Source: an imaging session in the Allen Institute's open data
# VIP cells in a mouse that stopped working: late surges, area by area, and a few cells that do the opposite

Sixteen minutes into an hour-long visual task, this mouse quit. She stayed nearly motionless while the images kept coming, and about once a minute she stirred: the wheel twitched, her pupil nearly doubled in width, and she settled again. These arousals, almost free of running, expose how the VIP interneurons of visual cortex respond to internal state.

VIP cells are often pictured as a fast, cortex-wide relay for arousal. Here they were slow and regional. They rose about two seconds after the pupil. Those in the higher visual area AL answered most arousals, while those in primary visual cortex waited for the strongest. Doing the task barely recruited them. And in one patch of area AM, five VIP cells burst together when the idle mouse's pupil was smallest, while several immediate neighbours did the reverse.

## The circuit and the experiment

VIP cells, named for the vasoactive intestinal peptide they make, are inhibitory neurons concentrated in the upper cortical layers. Other work has shown that they mainly inhibit somatostatin interneurons, which in turn inhibit the dendrites of pyramidal cells. Active VIP cells can therefore release the local circuit from inhibition. Somatostatin cells inhibit them in return, so the two populations compete. VIP cells also receive feedback from frontal cortex and input from the acetylcholine and noradrenaline systems (summarised in Garrett et al., 2020, eLife).

This Allen Institute session followed 123 VIP cells in a six-month-old female mouse by two-photon imaging of the calcium indicator GCaMP6f. There were 35 cells in primary visual cortex (V1), 38 in the lateral area LM, 25 in the anterolateral area AL and 25 in the anteromedial area AM. All were recorded together, about 11 times a second, at two depths per area between 121 and 217 µm. Activity is given as the percentage rise in fluorescence over baseline (ΔF/F). Pupil diameter is given as a multiple of its resting value, the median after the mouse quit.

A natural image flashed for a quarter of a second every three quarters of a second, and licking when the image changed earned water. About 4% of flashes were omitted. Trained on other pictures, the mouse was in her third session with these eight. Five minutes of grey screen came before and after the task, and a short film ended the session. She caught 49 of 63 changes in the first 16 minutes, typically in 0.41 s, and none of the next 256. In the whole 75 minutes she exceeded 5 cm/s on the wheel for only 14 seconds.

## Most activity comes in brief arousals

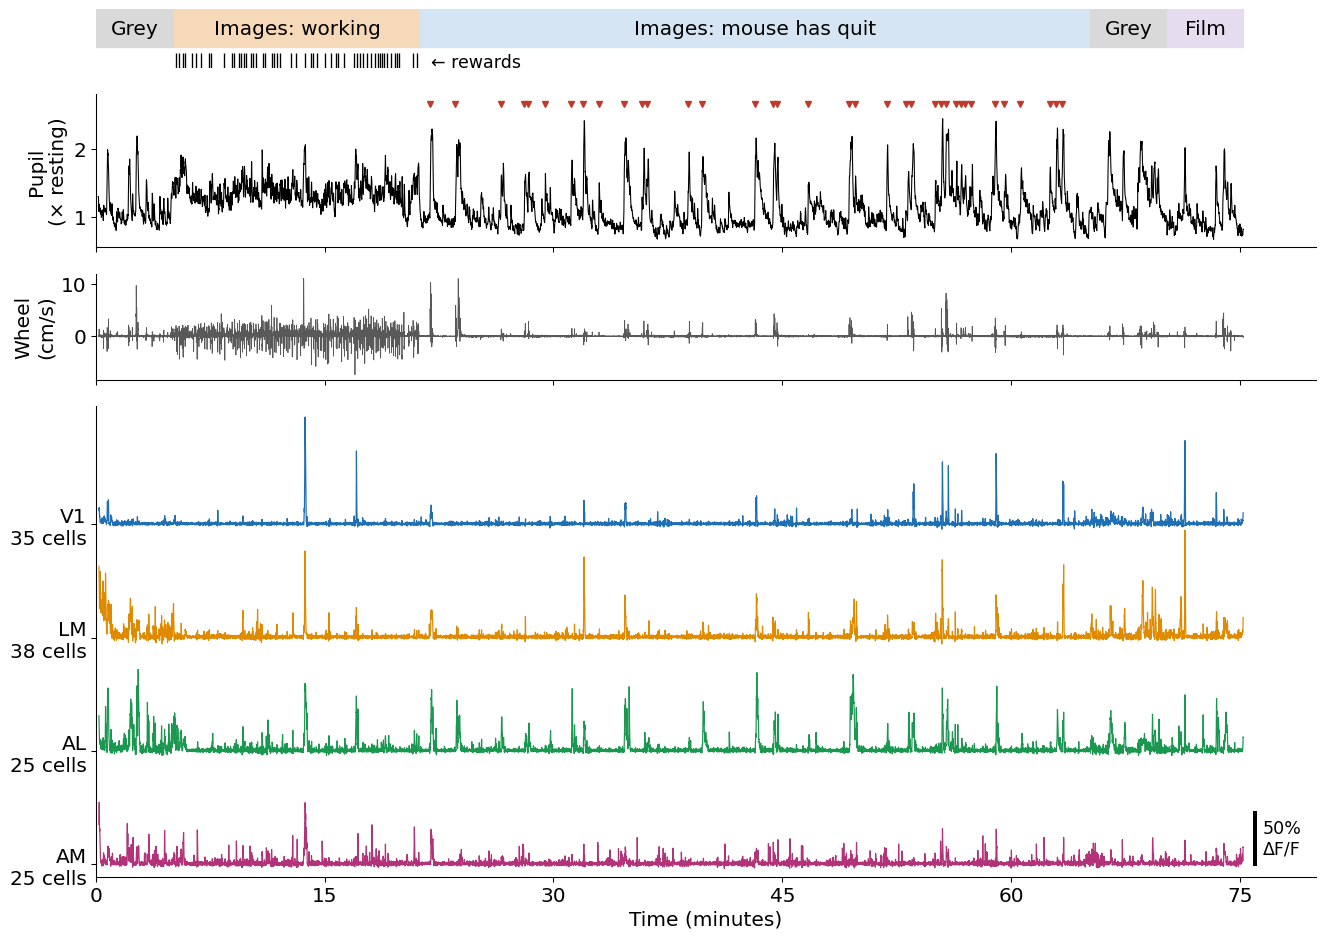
The figure shows the whole session. Red triangles mark 36 arousals in the 44 minutes after quitting. They took the pupil to a median of 1.9 times its resting width and showed no clear link to image changes or omissions. The 15 seconds following their onsets made up 20% of this period but held 65% of the firing inferred from the calcium signals. They also held 35 of the 39 large shifts of gaze.

Arousal raised activity in 86 of the 123 cells, more than randomly shifted timings could explain, and lowered it in three. Only 34 cells rose by more than 5% on average.

Walking was not required. In 28 of the arousals the wheel advanced less than 5 cm, and AL still surged in 18 of these. A surge here means that an area's mean activity exceeded 15% over one second. In held-out stretches of the recording, the pupil predicted 48% of the variance in AL activity and wheel movement up to 39%, and the two together did no better than the pupil alone. In V1 the figures were about 30% and 10%. Larger dilations came with more fidgeting (rank correlation 0.86), so arousal and small movements cannot be fully separated.

The surges came from the cells themselves. Cell bodies brightened over ten times more than the tissue around them, and the brain shifted sideways less during arousals (0.8 µm) than during drinking (1.5 µm), when the cells were mostly quiet. The likely drive is the neuromodulatory and feedback input that normally accompanies running, arriving here with little more than a fidget.

## The cells rise seconds after the pupil

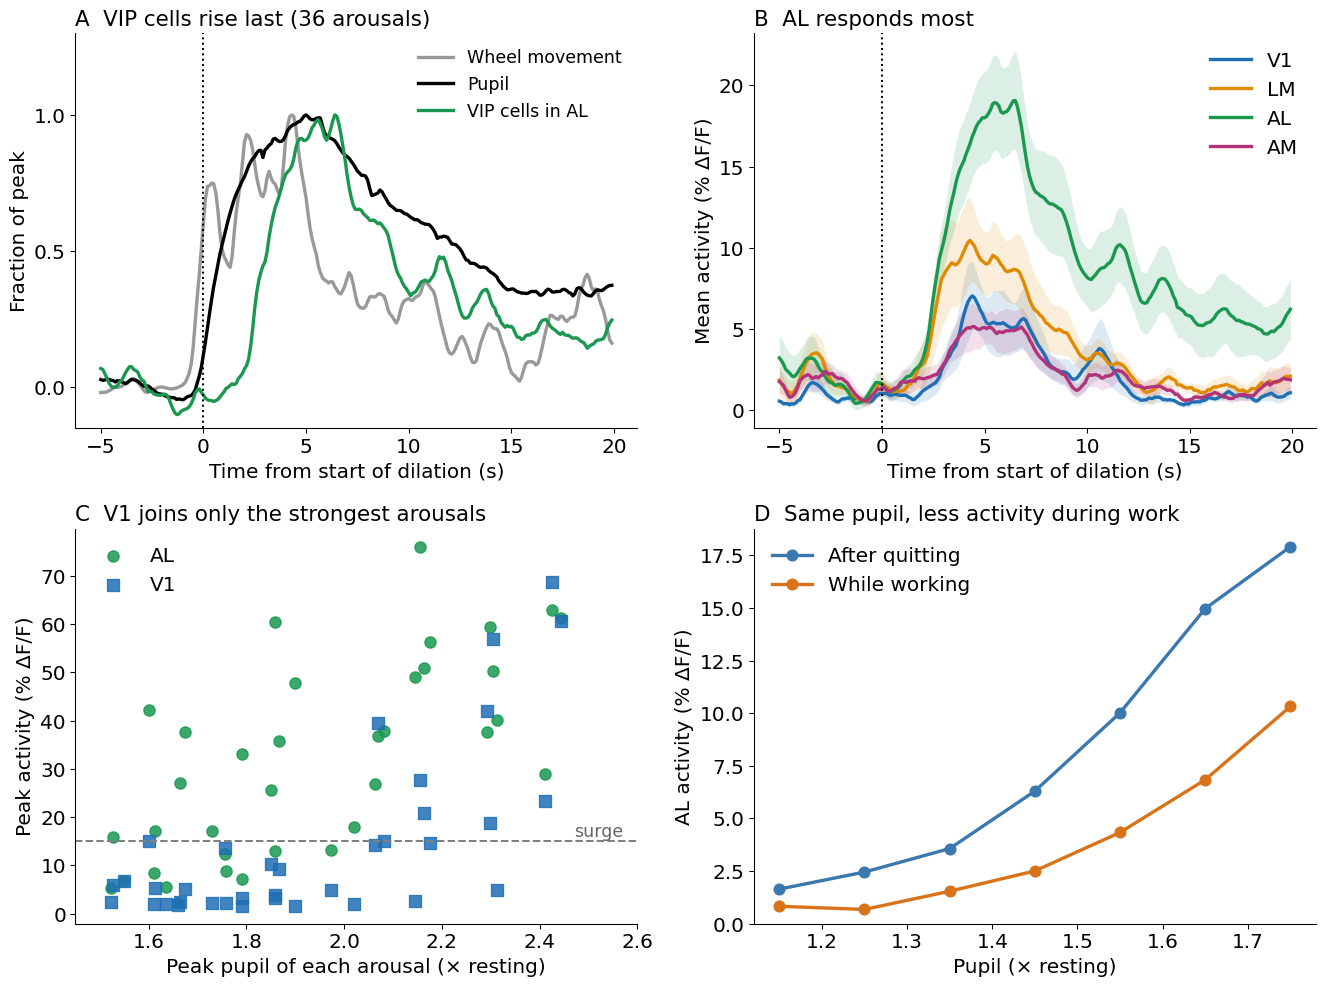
Panel A shows the order of events. Average wheel movement reached half its peak as dilation began, and the pupil reached half its peak 0.9 s later. VIP cells did not get there until 2.6 s in LM, 3.1 s in AL, 3.2 s in AM and 3.7 s in V1. For the first 1.5 s, with the pupil already widening, their mean activity barely changed. The flashing images were not the cause, since AL was similarly late in arousals on the grey screen.

The delay is far too long for the indicator or a clock error: the same cells answered image changes within a few tenths of a second, and brain and wheel movements coincided to about a tenth.

This order is unexpected. Noradrenaline and acetylcholine axons in cortex lead the pupil, by about 1 s and 0.5 s respectively (Reimer et al., 2016, Nature Communications). A simple relay of those inputs should lead it too. Measured as in that study, across all fluctuations and not just onsets, V1 did lead the pupil by half a second, but AL trailed it by 1.2 s.

In V1 a high threshold can account for the late start. Its activity stayed flat until the pupil passed about 1.7 times resting, so its cells fire mainly at the crest of an arousal. AL needs another explanation. It responded at much smaller pupil sizes, and if it simply followed the pupil it would have reached half its peak at 1.5 s. It was slow both to start and to stop: at 1.5 to 1.6 times resting, it was over twice as active while the pupil narrowed as while it widened. One guess is that arousal must build until VIP cells overcome their somatostatin rivals, after which the balance stays tipped for a while. Calcium imaging could miss a few early spikes, so what comes late is the strong firing.

## AL is recruited easily, V1 reluctantly

The four areas did not respond as one (panels B and C). Between 2 and 10 s into an arousal, activity rose by 11.7% in AL, 5.2% in LM, 3.2% in V1 and 1.9% in AM. AL surged in 26 of the 36 arousals, LM in 19, AM in 11 and V1 in 10. In these arousals V1 never surged without AL, and this held when the criterion for a surge was set anywhere from 10% to 30%.

Among the 21 arousals in which the pupil less than doubled, AL surged in 11 and V1 in none, though V1 twice came close. Among the 15 larger ones, AL surged in all and V1 in 10. When they surged, AL typically spent about five seconds above that level and V1 about three.

The V1 cells were perfectly capable of firing. In the session's eight largest V1 surges, between 21 and 30 of the 35 cells were active at once. They behaved like a group with a high shared threshold.

Acetylcholine and noradrenaline axons carry a state signal that is broadly coordinated across the cortex (Collins et al., 2023, eLife). The differences here may therefore arise locally, from receptors or from the strength of opposing inhibition. If VIP firing does release pyramidal cells, a moderate arousal would alter processing in AL while leaving V1 much as it was.

However, each area was sampled at a single site, and the deeper plane responded more in all four. Depth could explain the gap between V1 and LM, but not the twofold gap between AL and LM, which were imaged at almost the same depths. Also, nine of the ten V1 surges came in arousals that included a gaze shift, so a displaced retinal image may have helped to trigger them.

## Working for water hardly engages them

While the mouse worked, her pupil was 34% wider than at rest, she moved the wheel three times as much as she did later, and she licked more than 1,200 times. Yet mean VIP activity was 1.9% during work and 1.9% afterwards (1.1% between arousals). Raw brightness changed by less than 1% across the moment of quitting, so a shifting baseline was not hiding a large sustained signal. Still, the session's largest V1 surge came during work.

At the same pupil size, AL cells were less active during work (panel D). With the pupil between 1.5 and 1.6 times resting, they averaged 4.3% while she worked and 10.0% after she quit. More than half of this gap was AL's lingering activity after big arousals. Without the 15 seconds that followed any dilation beyond 1.8, the figures were 4.3% and 6.2%. AM tended the other way, though not reliably.

Rewards did little. The population rose by 1 to 2% in the first second, when the image change, the lick and the water all overlap. Between 2 and 6 s after the 54 rewards (five of them free) it rose by 0.9%, against 6.2% at the same delay into a spontaneous arousal. But rewards took the pupil to only about 1.6 times resting, and spontaneous arousals of similar size also gave about 1%. In mice first learning an auditory task, by contrast, reward activated most VIP cells across the cortex (Szadai et al., 2022, eLife). This mouse was well trained and her rewards were predictable, which may be the difference.

The task thus seems to have held the mouse at a moderate arousal, below the level that drives these cells hard. Work may damp AL a little further, but it came first and happened only once, so slow changes over the session cannot be excluded.

## In the idle mouse, five AM cells prefer the smallest pupil

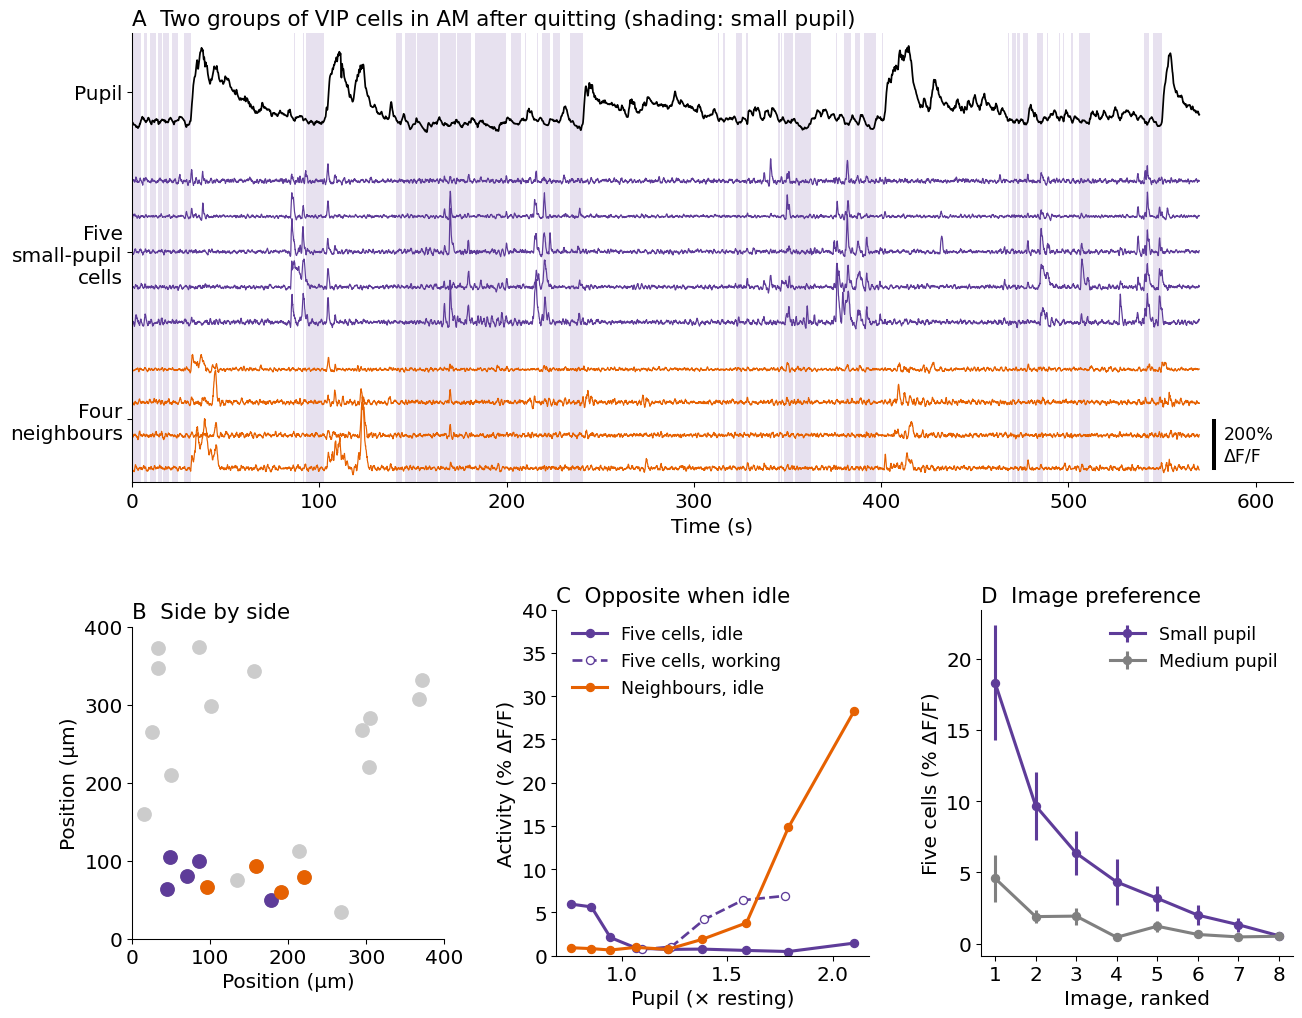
After the mouse quit, fifteen cells were reliably more active when the pupil was small (below 0.9 times resting) than when it was of medium size. In eight the difference exceeded 1.5 percentage points: two in V1, one in LM and five in AM. The five showed this preference in both halves of the period.

They lay within 140 µm of one another, spread over two depths (purple in the figure). They averaged 5.7% when the pupil was small and 0.8% when it was above its resting size. They fired in joint bursts lasting about 0.8 s, typically four cells at a time. Of 67 bursts, 51 came while the pupil was small, a state that occupied 28% of the time. Chance would give about 18. The eye was open as usual and the brain was still.

Four of the seven other VIP cells in the patch (orange) behaved conventionally, going from 0.8% at small pupil to 14% when it exceeded 1.5 times resting. Correlations among the five ranged from 0.29 to 0.53, but their correlations with these neighbours were only 0.03 to 0.13. Two cells just 16 µm apart in the same plane belonged to opposite groups. Stray light or a shift in focus would hardly sort neighbours so cleanly, and the five were distinct cell bodies.

The group also cared what was on the screen (panel D). At small pupil it averaged 18% during its best image and 0.6% during its worst, and its preferences were similar in the two halves of the period (correlation about 0.9). At medium pupil (0.9 to 1.3) the best image drew only 5%. The cells did not need an image, however. On the grey screen they averaged about 9% at small pupil and under 1% at large.

They are not simply drowsiness cells. They burst 33 times during the 16 minutes of work, when their relation to the pupil reversed (panel C, dashed): they averaged 1.3% below 1.3 times resting and 6.6% above 1.5. An equally wide pupil in the idle mouse left them almost silent, even as their neighbours surged.

Molecular subtypes of cortical interneuron are known to prefer different brain states, in step with the acetylcholine receptors they express (Bugeon et al., 2022, Nature). These five could be a distinct VIP subtype driven by a shared, image-selective local input, and perhaps inhibited by the VIP cells that arousal recruits. That is a guess. What the session shows is that two intermingled groups of VIP cells can be active at largely different times.

## The omission response outlasts the mouse's interest

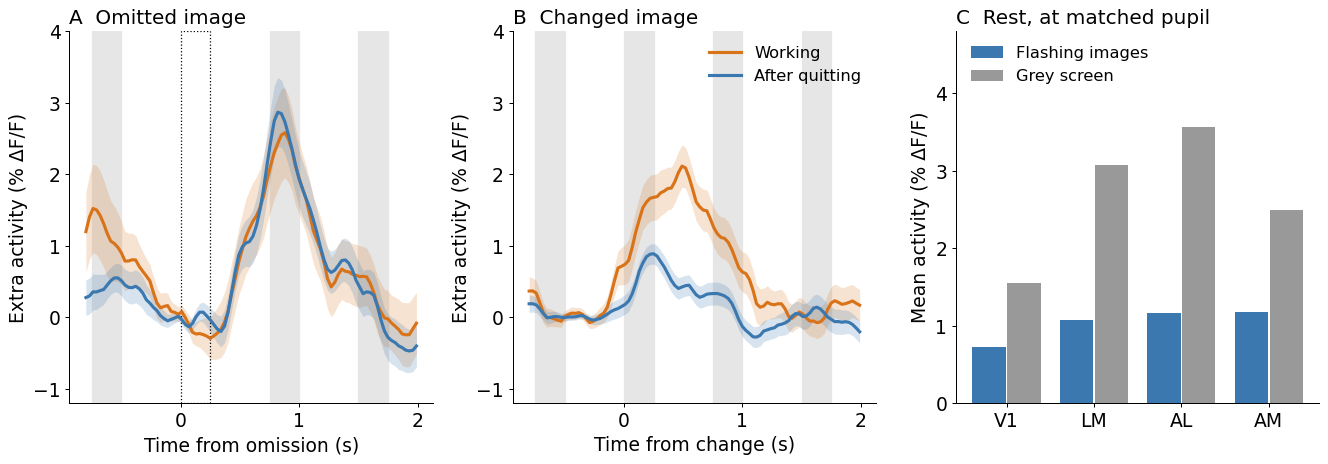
VIP cells are known to be driven by novel images, to be suppressed by familiar ones, and to ramp up when an expected flash is omitted (Garrett et al., 2020). In this third session with the images, the familiar pattern dominated. Ordinary repeated flashes moved the population by less than 1%. About 50 cells (41%) responded to omissions, or 42 under a stricter correction for surrounding tissue. Their activity began to climb about half a second into the gap and peaked as the next image arrived (panel A, where grey bars mark flashes). The response averaged 2.8% in LM, 2.5% in AL, 1.8% in AM and 1.1% in V1.

Quitting left the average unchanged: the response was 2.0% during work and 2.1% afterwards. It therefore does not require preparing to lick or working for water. State still seemed to matter, since at a moderately wide pupil it was 4.7% in the idle mouse and 1.7% in the working one.

The response to an image change did shrink, from 1.9% to 0.6% (panel B, which leaves out moments of high arousal). About half of that difference reflects a lower starting level during work, and the rest goes with licking. The response was 2.2% on 47 hits and 0.4% on 14 misses, and mistaken licks at an unchanged image brought the cells to the same level as hits. The stricter tissue correction cut the working response to 1.0%, and its slightly early start may be anticipation or a small timing offset.

## A blank screen releases the cells

Outside arousals, and at matched pupil size, VIP cells were more active with nothing to look at (panel C). They averaged 2.6% on the grey screen, leaving aside an unusually active first minute of imaging, and 1.0% during the flashes. The difference appeared in all four areas and in 99 of the 123 cells, though only 33 gained more than a percentage point. Inferred firing was about five times higher in the opening grey period and three times higher in the closing one, so steady drift cannot explain it. This fits the finding that VIP cells in V1 favour weak stimuli and are suppressed by strong contrast (Millman et al., 2020, eLife), probably because strong images recruit somatostatin cells.

A change of scene may contribute too. In the closing grey period, activity fell from 2.9% in the first minute to 1.3% thereafter, and the film brought a similar passing rise (3.0%, then 1.0%).

The cells that gained most from the grey screen tended to be those with larger omission responses (rank correlation 0.45, or 0.25 after allowing for each cell's signal size and noise). The omission ramp may then be partly the first second of release from visual suppression, which would need no prediction of the missing image. The evidence is modest, and the most active cells differed considerably between the two grey periods.

The partnerships between cells were more stable. Among 936 pairs lying in the same area at different depths, those that fluctuated together on the grey screen also did so during the images (correlation 0.57, against at most 0.25 with cell identities shuffled). On the grey screen, cells within 60 µm of each other sideways correlated at 0.15, and those more than 200 µm apart at 0.06. Cells in LM and AL were about as closely coupled to each other (0.09) as cells within LM (0.10), while V1 and AL were nearly independent (0.02). These groupings probably reflect local wiring and shared input.

## What this session adds

In this one mouse, flashing images held VIP cells down, a gap in the images let them rise a little, and strong spontaneous arousals drove them hard, late and area by area. Neither somatostatin nor pyramidal cells were recorded, so the consequences for the rest of the circuit remain an inference. A mouse that ran steadily might well have kept all four areas above threshold and made them look alike. In this still animal, the activity of a VIP cell depended on its area, on its local group, and on how strongly the mouse had just been roused.

